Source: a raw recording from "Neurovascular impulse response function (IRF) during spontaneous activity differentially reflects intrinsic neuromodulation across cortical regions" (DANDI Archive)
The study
The authors use widefield imaging through cranial windows in awake, head-fixed mice to ask how spontaneous neuronal activity relates to blood changes in dorsal cortex, and whether neuromodulators and arousal matter. Single cells are not resolved.

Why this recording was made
It is one of many resting-state recordings, not chosen for what it shows; no stimulus or drug is listed. Male Thy1-jRGECO1a mouse Thy1_307, implanted cannula, window over one hemisphere, anterior up (possibly rotated or mirrored). Left: population neuronal calcium (jRGECO1a). Middle: norepinephrine (GRAB-NE). Right: total haemoglobin (blood volume, from reflectance). All show the same field as change from each pixel's clip median: brighter is more, darker less, so steady differences are removed. Ranges, black to white: calcium -5.5 to +7.4% dF/F, GRAB -3.2 to +3.9% dF/F, haemoglobin -2.5 to +3.1 uM. Excerpt of 54 s, 181 frames, 0.3 s apart; middle and right are sampled every 0.6 s with one frame interpolated between. Smoothed; fluorescence corrected for haemoglobin absorption, but vessel artefacts can remain; motion and bleaching uncorrected by the movie's makers. Pupil (2 s means) is 59-66% of eye diameter, recording median 64. No spatial scale.

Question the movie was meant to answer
How do calcium, norepinephrine and blood volume vary over this cortex at rest, and are their changes related in space or time?

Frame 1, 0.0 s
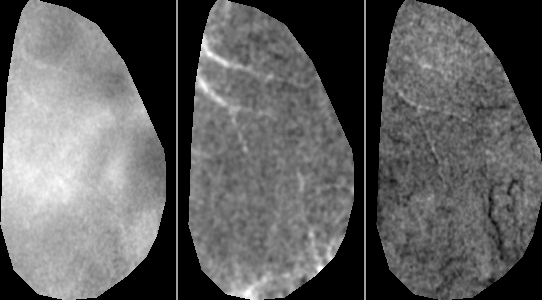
Three linked systems share this dorsal cortex. Excitatory neurons, mainly pyramidal cells, carry jRGECO1a, whose calcium signal reports pooled spiking and dendritic activity. Locus coeruleus axons branch widely through cortex and release norepinephrine, which GRAB-NE senses. Pial arteries and the vessels they feed set blood volume, read as total haemoglobin. In other work, local activity dilates arterioles with a lag of about a second, while norepinephrine can constrict them and also raises arousal, so blood volume may follow either influence or both. This resting recording asks how the three vary together without a stimulus.

At this moment the neurons are unevenly active: calcium is above its median across a broad central territory beside the long straight edge, probably the midline, and in a smaller patch lateral to it, while the far lateral cortex and an anterior patch are lower. This suggests separate areas are engaged together. Norepinephrine is fairly uniform, near its median; the bright branching lines follow vessels and probably reflect imperfect haemoglobin correction rather than release. Blood volume is slightly low over much of the tissue, somewhat higher anteriorly, with some anterior branches fuller and posterolateral vessels less filled than usual. The active territory has no matching blood increase yet; one frame cannot reveal a lag.

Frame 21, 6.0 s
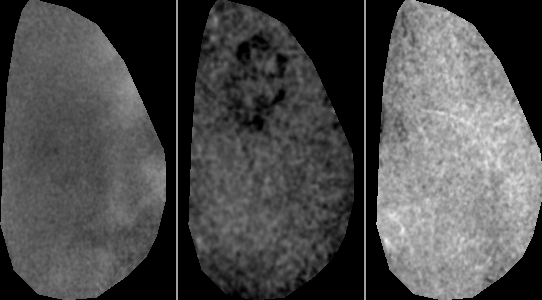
Neuronal populations keep changing which areas are active within about a second, rather than holding one pattern. The central activity fades by 0.9 s while far lateral cortex becomes strongly active. Lateral cortex then falls well below median by 2.1 s, a central patch and a posterolateral focus rise at 3.0 s, and by 6.0 s most of the cortex is quiet, with modest activity left along the lateral edge. Recurrent and long-range connections probably recruit these areas in turn, but the sampling is too sparse to show a travelling wave.

Blood volume swings across nearly the whole hemisphere. It first peaks at 1.2 s, most over central and medial cortex, about a second after those neurons were strongest at 0 to 0.3 s, as dilation driven by local activity would predict. It is high again at 3.0 and 6.0 s, the second time when neurons are quiet, so coupling alone does not explain every swing. Pulse, breathing or movement could add to changes this quick.

GRAB-NE rises to 5.4 s, then falls broadly by 6.0 s as haemoglobin rises. Norepinephrine may have declined, but the sharp anterior dark patches and reversing vessel contrast point to residual haemodynamic or motion error.

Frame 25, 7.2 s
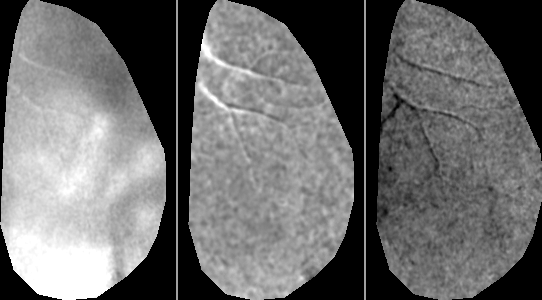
The cortex passes from quiet into strong, widespread neuronal activity in about half a second. A brief anterolateral focus at 6.3 s gives way to deep lateral quiet at 6.6 s. Calcium then rises medially by 6.9 s and over most of the hemisphere except anterolaterally by 7.2 s, strongest posteromedially, perhaps in visual cortex. Such fast, broad recruitment probably reflects shared thalamic or long-range cortical drive. The posterior patch exceeds the display range, and its sharp lateral edge recurs at the same place in other recordings of this mouse, so it is probably the border of a cortical area rather than an imaging error.

Blood volume falls meanwhile from high to slightly below median, most around medial vessels, beginning before the calcium surge. The surge therefore did not start this fall, and any dilation it drives should come later.

GRAB-NE rises broadly from low to about 1% above median. Norepinephrine release with constriction could link these opposite changes, but vessels bright in GRAB-NE and dark in haemoglobin show that correction error contributes, so the release is uncertain.

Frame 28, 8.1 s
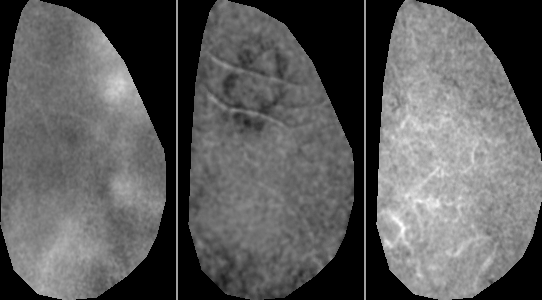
The widespread neuronal burst collapses within about a second, leaving smaller active areas. Posteromedial calcium fades progressively, and central cortex falls below median by 8.1 s. A lateral focus brightens at 7.5 s and persists weakly, while a new anterolateral focus emerges at 8.1 s. Recurrent inhibition or loss of shared excitatory drive could end the burst. The posterior patch's gradual fading across frames makes real activity more likely.

Blood volume now rises as calcium falls, the order expected of neurovascular coupling. Tissue is fuller by 7.8 s, then fine branches stand out in medial and posterior cortex, roughly within the earlier active territory. These differ from the long vessels that were dark before and are probably dilating arterioles. The match is imperfect, and a single global swing could still contribute; the 0.6 s sampling limits the lag estimate.

GRAB-NE drops as haemoglobin rises, as it did before 6.0 s. Less norepinephrine could relax vessels, but the same sharp anterior patches return, so correction or motion error remains plausible.

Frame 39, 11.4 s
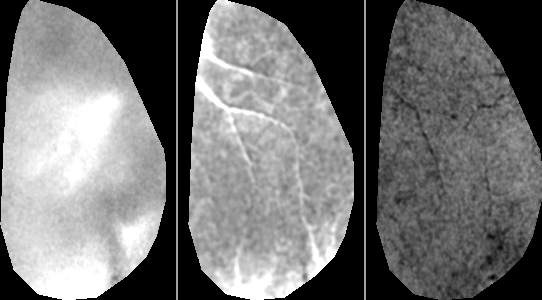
Neurons enter a second broad burst, with blood volume again falling and GRAB-NE rising. Calcium is mostly low at 8.7 s apart from an oblique central-to-lateral band. Anterolateral and lateral populations activate by 10.8 s, then much of the hemisphere by 11.4 s, strongest in a central band and posteriorly, while an anteromedial patch stays lower. Local recruitment probably gives way to shared thalamic or long-range drive.

The posteromedial branches that filled after the first burst stay full at 8.7 s, then fall below median by 9.6 s. Brief dilation followed by constriction would explain this, though movement could contribute. Blood volume recovers broadly by 10.8 s, then drops by 11.4 s as calcium surges, too soon to judge the vascular response to this burst.

GRAB-NE rises across tissue as well as along vessels. The mouse whisks and moves more in the 10 to 12 s window than in any earlier 2 s, so an arousal-linked norepinephrine pulse could accompany the burst and constrict vessels. The same movement could also shift the brain, and a branch bright in GRAB-NE and dark in haemoglobin shows correction error persists, so a pulse is not established.

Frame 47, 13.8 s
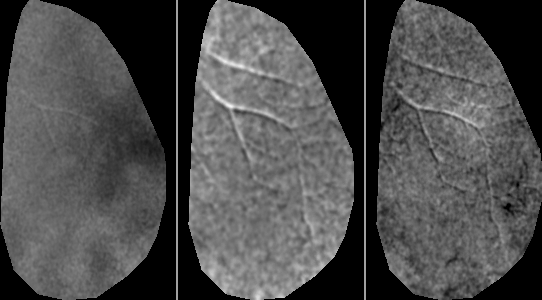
The second burst breaks up rather than simply ending, and a local blood response now follows one of its strongest sites. Neurons keep firing in a central-to-lateral patch and posterior areas at 11.7 s, shrink to a compact posterolateral focus by 12.3 s, then re-engage nearly the same central-lateral patch by 12.9 s. That return suggests a recurrently connected area being re-recruited. By 13.8 s the cortex is quiet, deepest laterally, consistent with inhibition or withdrawn shared drive.

Blood volume recovers from 11.4 s and concentrates around that central-lateral patch by 12.6 to 12.9 s, roughly a second after its first strong activity, staying raised at 13.5 s as calcium falls. Posteromedial cortex, also active in the burst, fills too. This is good evidence for local neurovascular coupling, probably arteriolar dilation, though the posterolateral focus lacks a matching rise.

GRAB-NE dips in tissue by 12.0 s, then is above its median at 12.6 s while blood volume is also raised, so the two are not opposed here. At 13.8 s the same vessels are bright in GRAB-NE and haemoglobin, and faintly in calcium, so their contrast probably reflects movement or correction error, not release.

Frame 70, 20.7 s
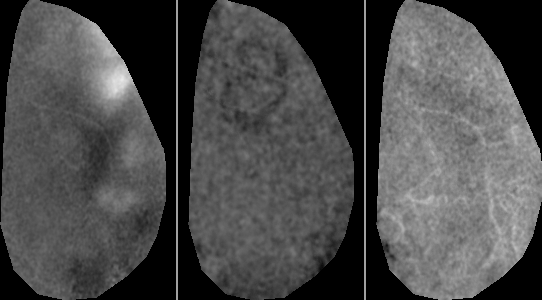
Neuronal activity moves from near-silence to a posterior burst and then to an anterolateral focus, while blood volume mixes local filling with hemisphere-wide swings. Most of the cortex is quiet at 14.1 to 14.4 s. A central patch and a posterolateral focus return at 15.0 s, and a burst strongest in posterior cortex peaks at 16.5 s. Posterolateral neurons re-engage at 17.4 and 19.5 s, around a quieter 18.3 s, before a strong anterolateral focus at 20.1 to 20.7 s. Repeated recruitment of similar sites suggests recurrent networks.

Blood volume empties at 14.4 s, surges almost everywhere at 15.6 s, and stays highest over central cortex at 16.8 s. At 17.4 s posteromedial vessels are selectively full, 0.9 s after the posterior burst, while anterior and lateral cortex are already falling. This is clear local coupling, probably arteriolar dilation. The whole hemisphere is depleted by 18.0 s and refills by 19.8 s. Fine central branches are full at 20.4 s, about a second after moderate central and posterior activity at 19.5 s, so coupling could contribute there too.

GRAB-NE peaks at 14.4 s as blood volume bottoms, as norepinephrine-driven constriction would predict. Later, however, blood volume peaks at 19.8 s and is already falling when GRAB-NE reaches its lowest at 20.4 s. Its main drop therefore came too late to cause the filling, and the anterior rings show residual haemoglobin error.

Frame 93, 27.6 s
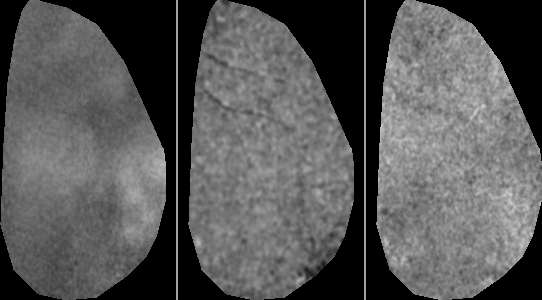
Neuronal populations now revisit two contrasting patterns, which suggests that the same linked networks are recruited and released repeatedly. Central-medial, posterior and posterolateral cortex activate together at 21.9 s and again, more weakly, at 24.9 to 25.2 s. Between them, activity shrinks to separate lateral and posterior foci at 23.1 s, and at 24.3 s anterior and lateral cortex reach the deepest quiet so far. Lateral neurons fall far below median again at 26.4 s, probably through withdrawn excitatory drive or inhibition, then become moderately active by 27.6 s.

Blood volume rises after both shared activations, by less than a second. It is low at 21.6 s and peaks at 22.8 s, then peaks again at 25.8 s. At 26.4 s it stays higher posteriorly and posterolaterally, where activity had been strongest, than anteriorly, as local coupling predicts. By 27.0 s the whole hemisphere empties, 1.8 s after the second activation, so brief filling followed by constriction or recoil fits better than filling alone.

GRAB-NE is modestly raised at 21.6 s as haemoglobin bottoms, then changes little in tissue. The same anterior vessels turn from bright at 21.9 s to dark at 27.6 s, favouring correction error or movement over release. Haemoglobin's continuing swings, including the 27.0 s fall with GRAB-NE near median, are therefore poorly explained by norepinephrine alone.

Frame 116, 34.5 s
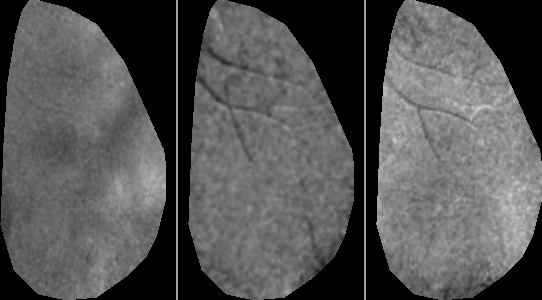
Neurons switch abruptly between opposite halves of the cortex, and posterolateral cortex gives the clearest sign here of local neurovascular coupling in both directions. A broad central, medial and posterior burst at 28.5 s is followed by a strong anterior and lateral flash at 29.7 s. After a pause, anterior and far lateral neurons flash again at 30.6 s while the rest fall silent, then central-medial cortex takes over at 31.2 s and activates broadly at 32.4 s. Each flash lasts about one 0.3 s frame, so competing recruitment is probable but the transitions are unresolved.

Posterolateral neurons stay outside the flashes, falling quiet from 29.4 s and deepest at 30.6 s, and their vessels stay empty from 30.0 to 31.2 s. After they re-engage at 31.2 to 33.0 s, these vessels are spared the sharp 33.6 s depletion seen elsewhere and are selectively full by 34.5 s. Arterioles probably constrict when local excitation is withdrawn and dilate after it returns. The rule is incomplete: far lateral cortex gains no prompt blood after its strong flashes.

GRAB-NE often opposes blood volume, high at 31.2 and 33.6 s as blood is low, and low at 31.8 s as it peaks. Yet it stays low through 28.8 to 29.4 s with blood volume near median. Norepinephrine pulses constricting vessels could contribute, but the anterior ring flips sign, and long vessels dark in haemoglobin are bright in GRAB-NE at 31.2 s but dark at 34.5 s, favouring movement or correction error.

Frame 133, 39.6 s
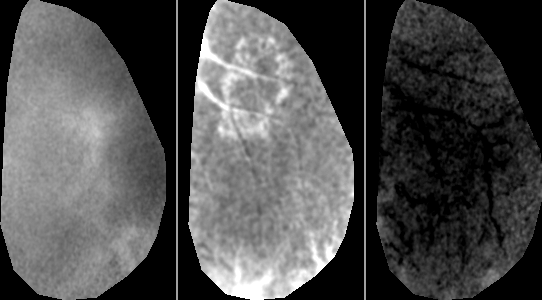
Blood volume drops sharply across the whole hemisphere, the deepest fall so far, about 1.5 to 2 s after a sustained neuronal burst. Haemoglobin is slightly raised at 38.4 s, but by 39.6 s central tissue is strongly depleted with its fine branches, as are the long vessels running from the midline, which are probably veins. The posterior margin is somewhat spared. Arteriolar constriction or recoil is plausible, but a fall this fast could include movement.

Neurons had just been very active: laterally at 36.3 s, central-medially and posteriorly at 37.2 s, then centrally, laterally and posterolaterally at 37.8 to 38.4 s. Filling after this is surprisingly weak, and small lateral vessels are depleted at 37.2 to 37.8 s despite lateral activity. Emptying also followed the bursts near 7, 13, 16.5 and 25 s by 1.5 to 1.8 s, so a rebound after activity may be part of the vascular response here. Calcium is moderate centrally and low laterally at 39.6 s.

GRAB-NE rises broadly as blood falls, as an arousal-linked norepinephrine pulse would. However, its rise is strongest in anterior rings, vessels and the posterior margin, and weaker in the most depleted central tissue, so correction error or brain movement probably dominates the pattern; a smaller true release remains possible.

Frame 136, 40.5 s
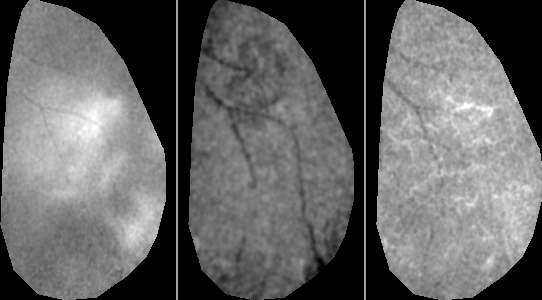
Blood now refills the hemisphere within about a second, and one local response stands out where neurons are most active. Central-lateral cortex is already moderately active at 39.6 s and intensifies by 40.2 s. A branching vessel over the same patch begins filling at 40.2 s and is the fullest by 40.5 s, probably an arteriole dilating through neurovascular coupling. Finer branches fill more widely, including outside the strongest activity, so a global rebound also contributes; 0.6 s sampling limits the lag.

Neurons recruit additional sites during this refill: compact lateral and posterolateral foci at 39.9 s, broader lateral, central-medial and posterolateral patches at 40.2 s, then a stronger posterolateral patch as lateral activity fades. Linked recurrent populations probably pass through these states.

The long vessels stay depleted while fine branches fill, as draining veins would behind dilating arterioles. GRAB-NE is still high at 40.2 s, when blood has already climbed from about -1.8 to +0.2 uM, so norepinephrine withdrawal did not start this refill. Its later fall, with the anterior rings and vessels reversing again, could be partly correction error.

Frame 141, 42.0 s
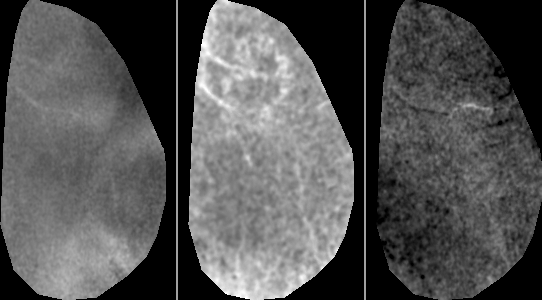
The hemisphere's arterioles fill and empty in a brief surge, and the vessel over the recently active central-lateral neurons holds its blood longest. Blood volume peaks at 40.8 s as a branching network fills far beyond that patch, then falls below median by 42.0 s, lowest posteromedially, while the central-lateral branch alone stays clearly full. Its neurons were strongest around 40.2 to 40.5 s and quiet by 41.1 s, so this supports local coupling: dilation probably outlasted firing while a shared constriction, or movement, emptied the rest. Small vessels just lateral to it are depleted, so the effect is very local.

Neuronal activity shifts to a compact lateral focus at 41.4 s, then to moderate posterior activity by 42.0 s. Posterior blood volume is falling, too early to judge a response.

GRAB-NE bottoms at the blood peak and rises as blood falls, fitting norepinephrine-driven constriction. But the anterior rings reverse, and long vessels turn from dark to bright in calcium too, so movement or correction error still limits that reading.

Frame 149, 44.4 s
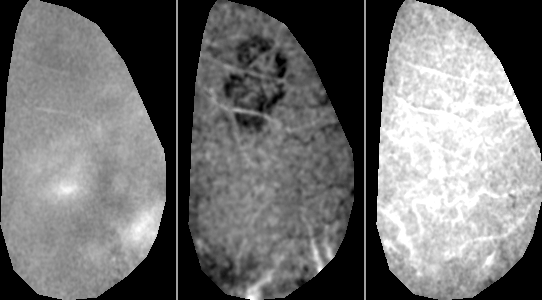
The pial arterioles probably dilate together, refilling nearly the whole hemisphere after sustained depletion. Blood volume stays low through 43.2 s and starts recovering by 43.5 s; fine branches fill next, and by 44.4 s most of the tissue is strongly filled, about a seventh of it beyond the display range. The long vessels still stand out as depleted at 43.8 s and fill last, as draining veins would, though movement could contribute.

Neuronal activity moves from a lateral focus at 42.3 s to a posterolateral one at 42.9 to 43.2 s, then spreads centrally and medially at 43.5 s. Blood volume peaks 0.9 s after that broad recruitment, so coupling could drive much of the filling, although blood rises beyond the active area. Vessels just lateral to the posterolateral focus empty after local quiet at 42.3 to 42.6 s and refill poorly, suggesting local constriction resisting the shared dilation.

GRAB-NE drops by 42.6 s while blood stays low, partly rebounds at 43.2 s, then declines as blood rises. In central-posterior tissue away from the rings it scarcely changes during the steep filling from 43.8 to 44.4 s. Norepinephrine withdrawal is therefore a poor trigger for this dilation, and the rings' reversal shows that haemoglobin error exaggerates the apparent fall.

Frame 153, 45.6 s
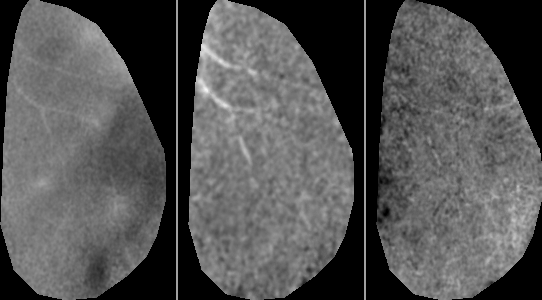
The arterioles' shared dilation reverses within about a second, and norepinephrine does not appear to start the reversal. Blood volume falls from its 44.4 s peak by 45.0 s while GRAB-NE is still falling, lowest posteriorly. Only afterward does GRAB-NE rise tissue-wide, slightly above median by 45.6 s, as blood drops further. A norepinephrine pulse could add constriction in this second phase, but passive recoil or movement may start the fall. This offset also means the two signals are not simple mirror images, although the anterior rings vanish and medial vessels stay bright in GRAB-NE and faintly in calcium, so artefact remains.

Neuronal activity shifts from central and posterolateral foci to lateral patches at 44.7 to 45.0 s, then a strong anterolateral focus at 45.3 s, before lateral cortex falls moderately below its median by 45.6 s, probably through withdrawn drive or inhibition. Posterolateral cortex, which had refilled poorly, now keeps the most blood, compatible with delayed coupling to its activity. The central focus leaves no such trace, and medial cortex empties most.

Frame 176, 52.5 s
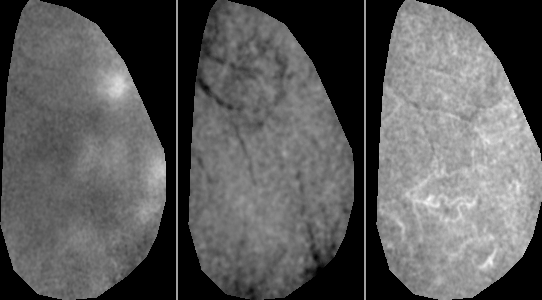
The arterioles go through two main cycles of emptying and refilling that GRAB-NE follows only loosely. Blood volume is lowest at 46.2 s and already recovering at 46.8 s, when GRAB-NE peaks, so a norepinephrine pulse does not lead this emptying, and the bright anterior rings and vessels keep artefact likely. By 48.0 s blood has recovered and GRAB-NE is near median. At 49.2 s GRAB-NE rises across tissue with little large-vessel contrast, so release is more credible, yet blood is low mainly laterally. Hemisphere-wide depletion follows at 50.4 to 51.3 s, when GRAB-NE is back near median. Delayed constriction could explain that, but a simultaneous mirror relation cannot.

The same winding central branch fills at 48.0 and 52.5 s. Brief local activity, at 47.4 and 51.9 s, comes 0.6 s before each filling, as neurovascular coupling would predict. Blood was already rising by 51.6 s, however, so this compliant vessel, probably an arteriole, also joins shared dilation.

A lateral population is strongly active at 46.2 s and an anterolateral one at 48.0 and 52.5 s, with posterolateral foci between, probably recurrent networks being re-engaged. Lateral vessels stay depleted through 49.2 and 50.1 s despite that posterolateral activity, weakening local coupling there.

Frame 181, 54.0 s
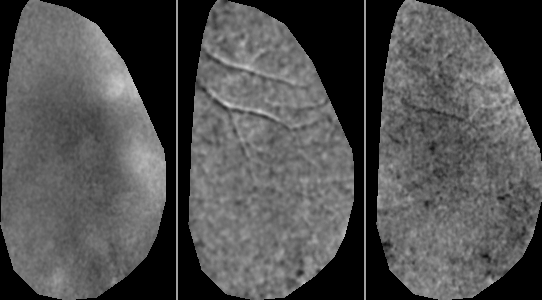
The hemisphere's vessels complete another shared filling and emptying while neurons switch between separate areas. Blood volume peaks at 52.8 s, then is back near its median by 53.4 s as the winding central branch loses its contrast, probably through arteriolar constriction or recoil. By 54.0 s central tissue is lowest, after deep neuronal quiet there, while fine anterolateral branches keep more blood near a repeatedly active population. Local coupling may therefore shape a fall it does not cause.

Anterolateral and lateral neurons fire strongly at 52.8 s. At 53.1 s most of the cortex falls silent, deepest laterally, with only a posterior patch spared near its median. The anterolateral population re-engages by 53.4 s. Moderate activity is widespread at 53.7 s, then largely anterolateral and lateral at 54.0 s, probably through recurrent recruitment and inhibition.

GRAB-NE rises from low to near median as blood falls, again compatible with norepinephrine-driven constriction. However, the long vessels stay bright in GRAB-NE at 53.4 and 54.0 s while their haemoglobin contrast turns from bright to faintly dark, so movement or correction error leaves that link unproven.

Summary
Excitatory populations are recruited through recurrent and long-range connections, while arterioles set blood volume under local and shared influences that may include norepinephrine. Over 54 s, neurons switched between areas within about a second. Broad bursts, including 7.2, 11.4, 16.5, 28.5 and 37.5 s, broke into smaller foci. Central, posterolateral, lateral and anterolateral populations were re-engaged repeatedly, with abrupt anterior and lateral flashes at 29.7 and 30.6 s.

Blood volume swung mainly as one hemisphere-wide signal (about 83% of its smoothed variance), emptying deeply at 39.6 s and peaking at 40.8 and 44.4 s. It tended to fill about 0.6 s after activity and empty about 1.8 s after it. Local filling also followed activity: centrally at 12.6 s, posteromedially at 17.4 s, posterolaterally by 34.5 s, and along a central-lateral branch kept full at 42.0 s.

GRAB-NE often rose as blood fell, but most clearly at vessels, window edges and anterior rings. The rings' contrast follows blood volume almost perfectly in reverse (r = -0.90), so haemoglobin correction error is a major part of this signal.

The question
This movie answers partly. Calcium varies most richly in space; blood volume is mostly shared, with smaller regional differences. The two are related in time. Whole-field calcium correlates with blood volume 0.6 s later (r = 0.38) and oppositely 1.8 s later (r = -0.49), both beyond time-shifted controls. After removing the shared signal, local calcium still predicts local blood volume 1.2 s later (median r = 0.30; chance at most about 0.07), most strongly in central, central-lateral and anterior cortex and weakly laterally. In another clip of this mouse calcium also leads by 0.6 s (r = 0.74), but without the later emptying, so that rebound is not general.

GRAB-NE and blood volume are opposed over the whole field (r = -0.56 at the same moment), but only weakly in central-posterior tissue away from vessels and rings (r = -0.18). GRAB-NE tends to follow rather than lead: blood recovered before it fell at 40.2 s, and fell before it rose at 45.0 s. In another mouse, a mutant sensor that cannot respond to norepinephrine fluctuated almost as much, and a large fraction of GRAB responses in other work is also seen with GFP (PMC12119086). GRAB-NE did not track pupil, whisking or movement here. How norepinephrine varies, and whether it constricts vessels, therefore stays unresolved. One short clip cannot prove cause.

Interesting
1. Two fine vessels, the central-lateral branch and a winding central one, fill soon after local activity, whereas the long vessels near the midline fill about half a second later. The fine ones are probably arterioles and the long ones draining veins. Moderately sure; test with two-photon diameter and flow imaging, and separate oxy- and deoxyhaemoglobin.

2. Blood volume cycles roughly every 3 to 4 s throughout. Vasomotion or repeated neural bursts could cause this, but blood is sampled only every 0.6 s, so breathing or heartbeat could masquerade as a slow rhythm. Low confidence; test with the full 10 Hz recording, respiration and motion traces.

3. Lateral and anterolateral cortex often depart from medial cortex: they dominate at 30.6 and 54.0 s, while central activity dominates at 11.4 s. Once shared activity is removed, lateral and medial calcium are opposed (r about -0.6), although removing a shared signal itself favours opposition. Networks tied to facial or body movement could explain this. The pattern is fairly clear, its cause a guess; test with atlas registration, behavioural video and regional silencing.

